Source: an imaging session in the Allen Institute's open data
# In layer 5 of visual cortex, a fidget does as much as a run

This mouse ran 219 metres in its first quarter of an hour under the microscope. Then it stopped, and for the remaining 48 minutes it mostly sat, now and then rocking its wheel, usually by millimetres and sometimes by centimetres. The output neurons of its primary visual cortex were at least as active after those fidgets as during the run. For a moment after each one, they were on average about twice as active as during stillness, and most of the extra response went to the visual patterns that each cell already preferred.

The same cells could get by on very little activity. In the motionless animal a typical grating drew a large response from only a few of them, yet the population still signalled the orientation of stripes at 5% contrast. In this session, movement went with stronger and earlier responses in layer 5, and with little change in which orientation it reported.

## The cells and the experiment

Layer 5 pyramidal neurons carry the results of cortical processing to other cortical areas and to targets such as the striatum, thalamus and superior colliculus. Each sends a long apical dendrite, the trunk, towards the brain surface, where its branches collect feedback from other regions. The Rbp4 mouse line used here labels layer 5 excitatory types broadly (Millman et al., 2020, eLife), so the destination of any one cell's axon is unknown.

The cells contained the calcium indicator GCaMP6f. Eight planes in one 400 µm wide patch of cortex, at nominal depths of 155 to 330 µm, were each imaged 9.5 times a second. These depths are shallow for layer 5, so the cells' identity rests on the mouse line. The three deepest planes held 108 distinct cell bodies, counting once any that appeared in two planes. Of these, 83 were clearly active and away from the image edge, and they are "the cells" below. The three shallowest planes cut through dendrites and held 23 active trunks or bundles of trunks.

The mouse, a five-month-old male, had no task. It watched 1,120 trials, nearly all gratings that drifted for two seconds in one of eight directions, separated by one second of grey. Two blocks varied contrast from 5 to 80%, and two varied drift rate from 1 to 15 cycles per second (Hz). Six minutes of grey screen divided the session. By luck, the mouse ran through the first contrast block and rested through the second.

Signal sizes are given in noise units, multiples of each cell's own background fluctuation. A "transient" is a calcium peak of at least five such units and probably marks a burst of spikes. "Neuropil" is the mesh of labelled processes around the cells; its glow has been subtracted from their signals. Error bars and bands in the figures are standard errors.

## 1. A few millimetres of movement rival steady running

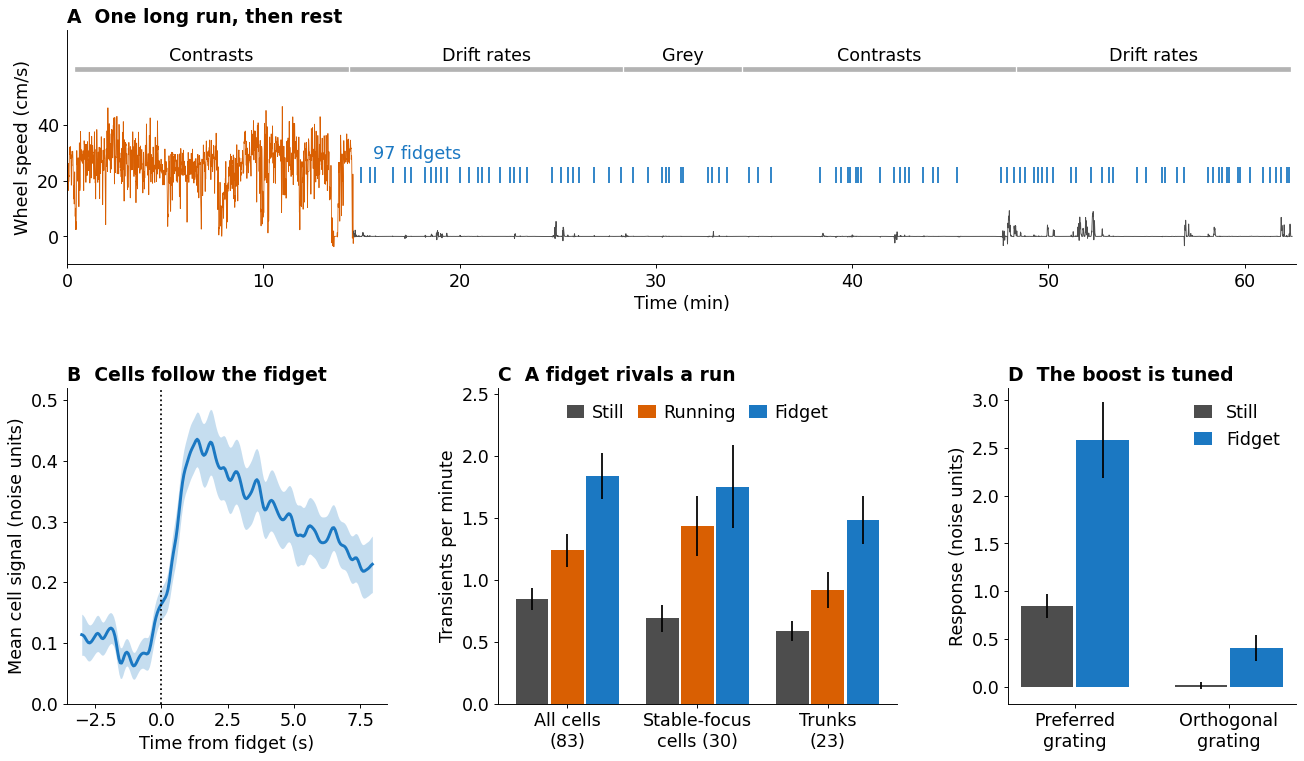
After the run ended, the mouse made 97 fidgets, meaning wheel movements that broke at least five seconds of stillness (panel A). The median fidget lasted half a second, peaked at 1 cm/s and moved the wheel 4 mm. About a quarter were longer bouts, lasting over two seconds and typically covering 5 cm. The run had averaged about 25 cm/s.

The average cell produced 0.85 transients per minute during stillness, 1.24 during running and 1.84 in the three seconds after a fidget began (panel C). Fidgets significantly excited 28 of the 83 cells and suppressed none. Size mattered: the smaller half of the fidgets gave 1.35 transients per minute and the larger half 2.31, and the long bouts supplied half of all the extra transients. Even so, a movement of about 2 mm brought the population to roughly its running level. Stronger gratings do not explain this, since fidgets gave 2.4 per minute in the block that repeated the gratings of the run.

Fidgets also accompanied the most concerted activity of the hour. Up to 18 cells produced transients within the same second, whereas cells sharing only their visual responses would typically have peaked at ten. The largest of these events came during the rest period, within half a second of wheel movement and mostly in bouts lasting several seconds.

Whether fidgets actually exceed running is less certain. The focus seems to have drifted, and cell bodies stood out about 25% more brightly after the run, which favours later events. In the 30 cells whose brightness held steady, the rates were 0.69 when still, 1.43 when running and 1.75 after fidgets, and the last two did not differ reliably (p = 0.27). Trunks, which pass through the focal plane and depend less on focus, did favour fidgets over running (1.48 against 0.92, p < 0.001). The safe conclusion is that the average fidget at least matched this run.

The cells are evidently not reporting speed. They may follow a signal related to moving, or a brief surge of arousal that also moves the body. In other mice, noradrenergic axons in cortex are active with quick pupil dilations, while cholinergic axons stay active through locomotion (Reimer et al., 2016, Nature Communications). Either could contribute here; neither these axons nor the pupil could be examined.

## 2. Fidgets amplify what each cell already prefers

A movement signal could add the same drive whatever was on the screen, or it could amplify the visual response. Here it mostly amplified (panel D). Fifty-two cells showed a preferred orientation during the opening run. Later, on trials with wheel movement, their response to that orientation rose from 0.85 to 2.58 noise units. Their response to the orthogonal orientation rose only from 0.01 to 0.41.

The difference between preferred and orthogonal responses, called the tuned response below, therefore grew 2.6-fold, from 0.83 to 2.17. It grew in 44 of the 52 cells. The gain depended on the movement: about 1.5-fold for less than 5 mm, and threefold or more beyond a centimetre. On still trials within ten seconds of a movement trial the tuned response was just 0.97, so long spells of alertness explain little of the effect.

Shaking of the brain is also a poor explanation. It would not respect each cell's favourite orientation, and it should move cells out of focus as well as into it. Fidgets were followed by 752 upward transients and one equally large downward deflection. A shift of gaze or a widening of the eyelids could strengthen tuned responses, however, and cannot be excluded.

The 11 fidgets made in front of the grey screen raised the mean cell signal by only 0.01 noise units, against 0.29 for fidgets during grating blocks. This would fit an amplifier that needs an input. Those fidgets were few and rather small, however, and with size taken into account the difference is borderline (p = 0.055). Transients did rise after them, from 0.7 to 1.2 per minute, so movement may also add some drive of its own.

The result departs from a large survey in which fidgets raised or lowered activity in up to 47% of excitatory neurons in visual cortex without modulating their visual responses (Ramadan et al., 2022, eNeuro). That study identified startle-like movements on video. The movements here mostly rocked the wheel back and forth and may be a different behaviour, such as shifts of posture, grooming or abandoned attempts to run.

## 3. The cells follow the movement and do not announce it

Layer 5 gave no clear warning of a fidget (panel B). No cell changed its activity significantly in the preceding second. The population showed only a marginal rise in the last 0.3 seconds (p = 0.06), when the body may already have been moving.

On average the cell signal reached half its peak about half a second after the wheel moved and peaked at 1.4 seconds, but this was no fixed delay. After fidgets shorter than a second it was halfway up by about 0.2 seconds and peaked at 0.8. In longer ones it kept building for nearly two seconds. The neuropil reached half its peak within about 0.1 seconds, although it is also more exposed to movement artefacts.

The effect ended promptly. Transients came at 2.4 per minute while the wheel moved and were back to 0.9 between one and two seconds after it stopped. The long tail in panel B probably reflects further movements and lingering calcium.

Gratings did not appear to provoke the fidgets: 71% of those in grating blocks began with a grating on the screen, which was the case 67% of the time. A plausible reading is that a signal arises elsewhere, accompanies the movement and reaches these neurons as an input.

## 4. During the run, responses came earlier and some grew larger

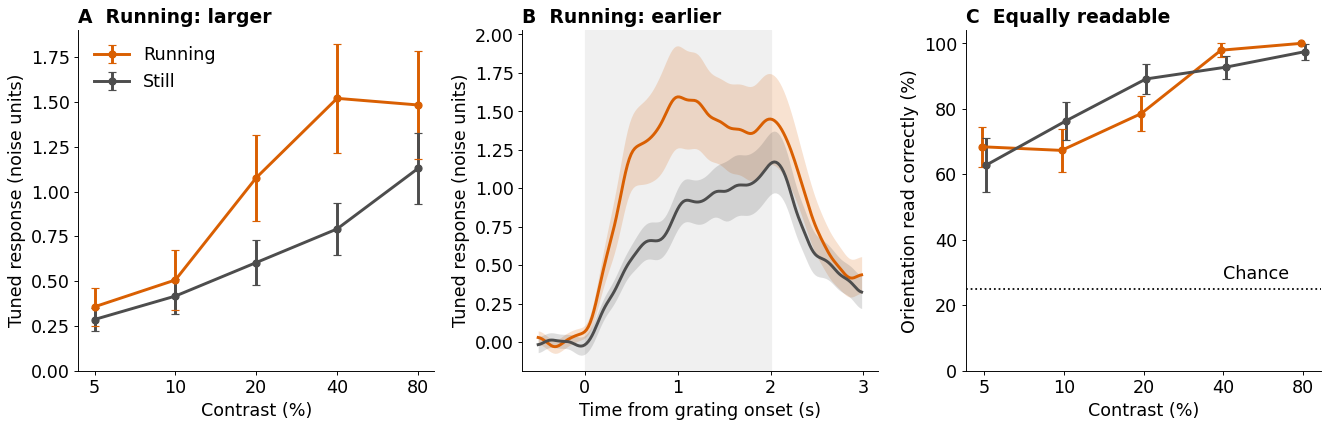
The two contrast blocks showed the same gratings to a running and a resting animal. At 20–80% contrast, the average tuned response was about 1.5 times as large during the run (95% interval 1.0 to 2.1; panel A). There was no reliable gain at 5–10%. The drift in focus probably hid part of the effect, since cells with stable focus roughly doubled their response.

The gain was unevenly shared. Little more than half of the tuned cells increased at all, and ten of them accounted for essentially the whole net increase. Orientation preferences held: among 45 cells tuned in both states, the median shift was 6°.

The clearer change was in the shape of the response (panel B). In the still mouse, the tuned signal crept upward for the full two seconds of the grating. In the running mouse it rose quickly and levelled off, reaching half its peak at 0.34 seconds instead of 0.56. Of 30 cells that responded well in both states, 24 shifted their response earlier. The average response doubled in the first second, while the difference near the end was no longer significant. Meanwhile the neuropil's slow shared fluctuations, at 1–4 Hz, had less than half their resting power, as expected of an aroused cortex.

There was only one run, and it came first, so running cannot be separated from novelty or time in the session. A simple fading of responses does not fit, though. The one grating type common to all four blocks gave tuned responses of 1.48, 0.66, 1.13 and 1.03 in order, lowest just after the run ended.

Acetylcholine is a good candidate mechanism. Yogesh and Keller (2024, eLife) found that locomotion shortens visual response latency in layer 5 but not in layer 2/3. Stimulating cholinergic axons likewise made layer 5 responses larger and earlier. This session shows a similar pair of effects.

## 5. Rare, unreliable events carry a dependable message

Large events were scarce. The median cell produced 0.8 transients per minute, and the busiest fifth of the cells produced 46% of them. A typical grating drew a transient from 3 of the 83 cells. Even its best direction, at high contrast and a slow drift, drew one from the median tuned cell on only 15% of trials. Just 5 of 76 tuned cells managed it more than half the time.

Together the cells were nonetheless very informative (panel C). A readout based on the drift-rate blocks could name which of four orientations was showing in single trials of the contrast blocks, where guessing gives 25%. At 80% contrast it was right on 100% of running trials and 98% of still trials. At 5% contrast it was still right on 68% of running trials (39 of 57) and 63% of still trials (22 of 35). Activity just before the grating gave chance performance.

Over the full two seconds, running therefore brought no evident gain in accuracy, even when each state was given its own readout (61% against 64% at the lowest contrast). The sharper focus later in the session may have hidden a modest advantage. The message did arrive sooner during the run. From the first half second alone, orientation at 20–80% contrast was read correctly on 76% of running trials and 60% of still trials.

Much of the information lay in signals too small to count as transients. With every large event left out, accuracy was still about 50% at the lowest contrast and 85–90% at the highest. The probable reason is that the cells often fire a few well-tuned spikes, which this indicator barely registers, and only occasionally burst. Light from tuned neighbours may contribute too, since the neuropil also carried orientation. If this reading is right, the sparseness seen here describes bursts more than spikes.

## 6. Fast gratings leave a pattern without raising total activity

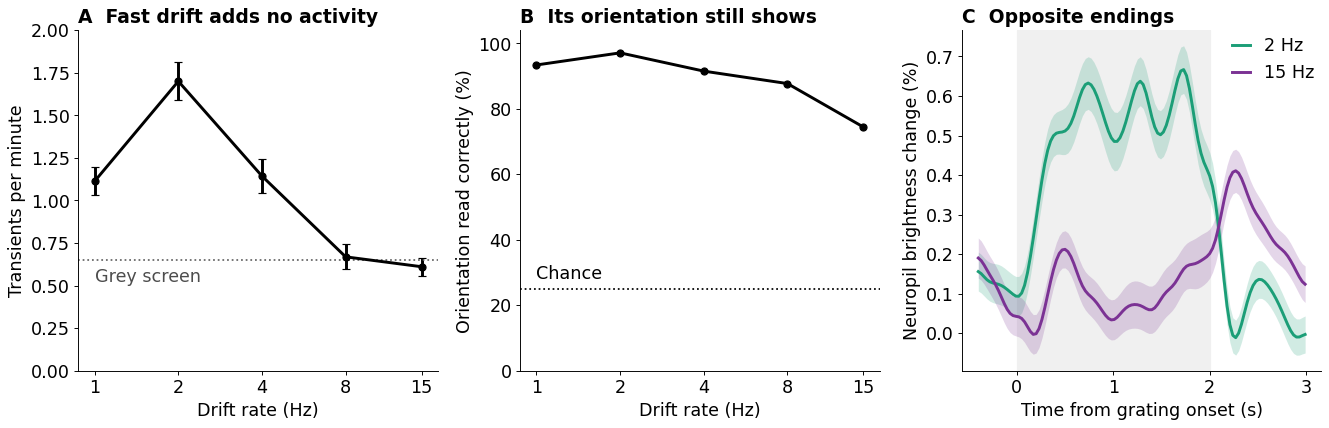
In the still mouse these cells favoured slow motion. Of 60 cells selective in the drift-rate blocks, 12 preferred 1 Hz, 29 preferred 2 Hz and 14 preferred 4 Hz. Only five preferred anything faster. Gratings at 2 Hz drove 1.70 transients per minute. At 8 and 15 Hz the rates were 0.67 and 0.61, no different from the 0.65 seen during the long grey period (panel A).

Layer 5 had not lost sight of the fast gratings. Their orientation could be read correctly on 88% of held-out trials at 8 Hz and 74% at 15 Hz (panel B). They changed which cells were active while leaving the total nearly unchanged. One plausible cause is that fast gratings recruit enough inhibition to offset their excitation in all but the best-matched cells.

The ends of the gratings offer a weak hint of this (panel C). When a 2 Hz grating stopped, the neuropil dimmed by 0.5%. When a 15 Hz grating stopped, it brightened by 0.2%, as it might on release from inhibition. That change is no larger than a ripple of about 0.3% that follows the stripes at every drift rate and is probably stray screen light. The cell bodies also gave it little support: only 2 of 83 became significantly more active after fast gratings ended.

## 7. The trunk shares at least half of the cell body's events

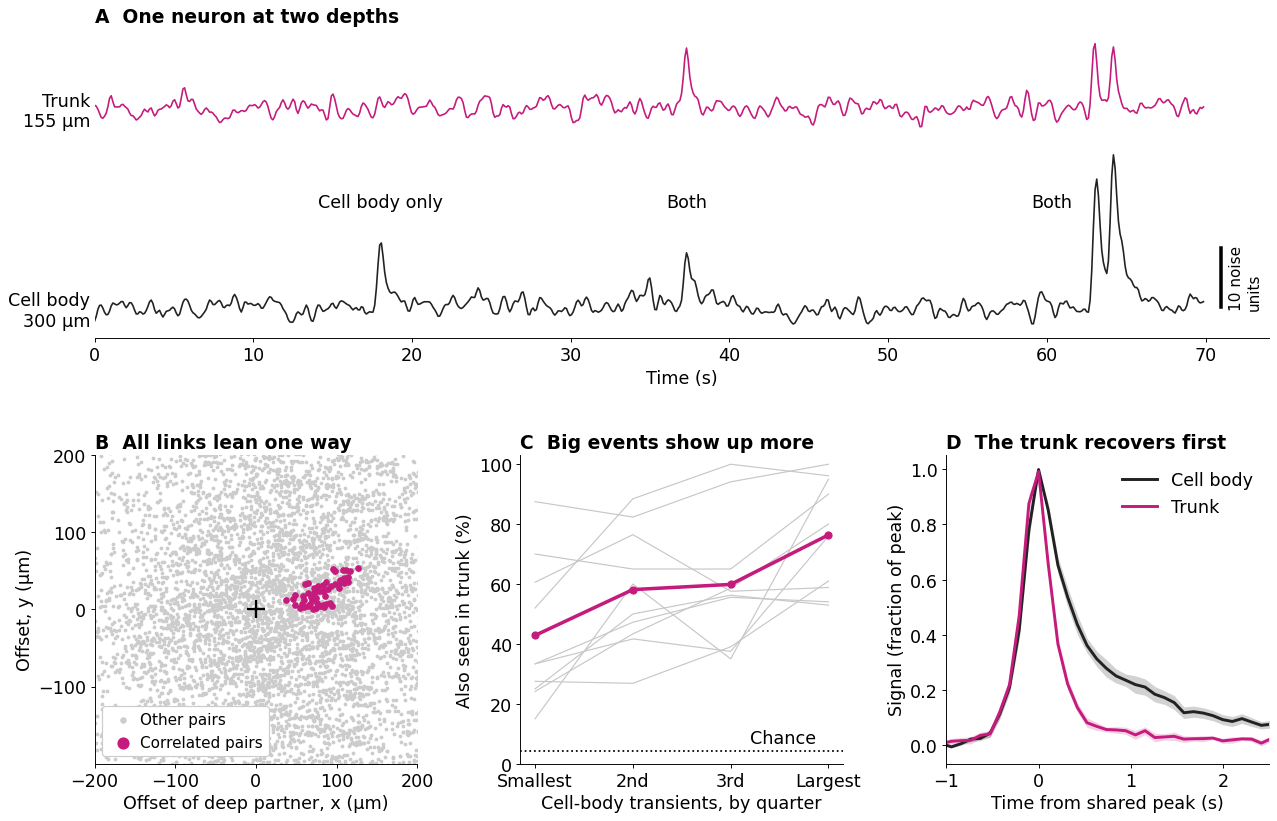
The stacked planes appear to have caught some neurons at two levels (panel A). Of 8,120 pairings between a shallow and a deep structure, 53 fluctuated together beyond their stimulus responses, with correlations above 0.15. All 53 lay along one slanted direction, in a corridor containing just 6% of the pairings (panel B). Parallel dendrites crossing the planes at a tilt would give this pattern. Light leaking straight between planes, or input shared across the field, would not.

Ten pairs of trunk and cell body, chosen for their clear correlation and 100 to 175 µm apart in depth, had similar direction tuning (median correlation 0.74, against 0.06 for mismatched pairs). In the median pair, 52% of cell-body transients were visible in the trunk, where chance would give 4%. The share rose from 43% for the smallest quarter of events to 76% for the largest (panel C). Running did not measurably change it (52%, against 57% at rest). Shared events fell to half their peak in about 0.2 seconds in the trunk and 0.35 seconds in the cell body (panel D), probably because a thin process clears calcium faster.

In the other direction, 72% of trunk transients were visible in the cell body. The remainder need not be independent dendritic spikes. In five trunks examined more closely, many coincided with activity in a second deep structure nearby, suggesting that a single bright spot can contain dendrites from several neurons.

Francioni et al. (2019, eLife) found strong but asymmetric coupling in these neurons, unaffected by locomotion. About 40% of somatic events faded before reaching the far end of the apical tuft, but only 14% were lost between cell body and trunk. The larger loss here probably owes much to the faintness of the trunks. Events that seemed to be missing still left an average trace there of about 0.7 noise units, and noise would hide small events more often even if all of them arrived. The 52% is therefore a lower limit for these pairs, and it does not show that the trunk filters events out.

## What this suggests about the circuit

In this one mouse, layer 5 kept a stable and sensitive representation of orientation whether the animal ran or sat. The strength of that representation varied with behaviour, and it could change within a second and with very little movement. Dividing the hour into "running" and "stationary" would have placed the most concerted activity of all in the stationary category.

One guess ties the findings together. Sparse, tuned firing may keep the visual message available at all times, while arousal turns some of that firing into bursts that travel up the trunk and act more strongly on distant targets. Testing this would need spikes, eye position, pupil size and neuromodulator release recorded together in an animal that starts and stops many times.

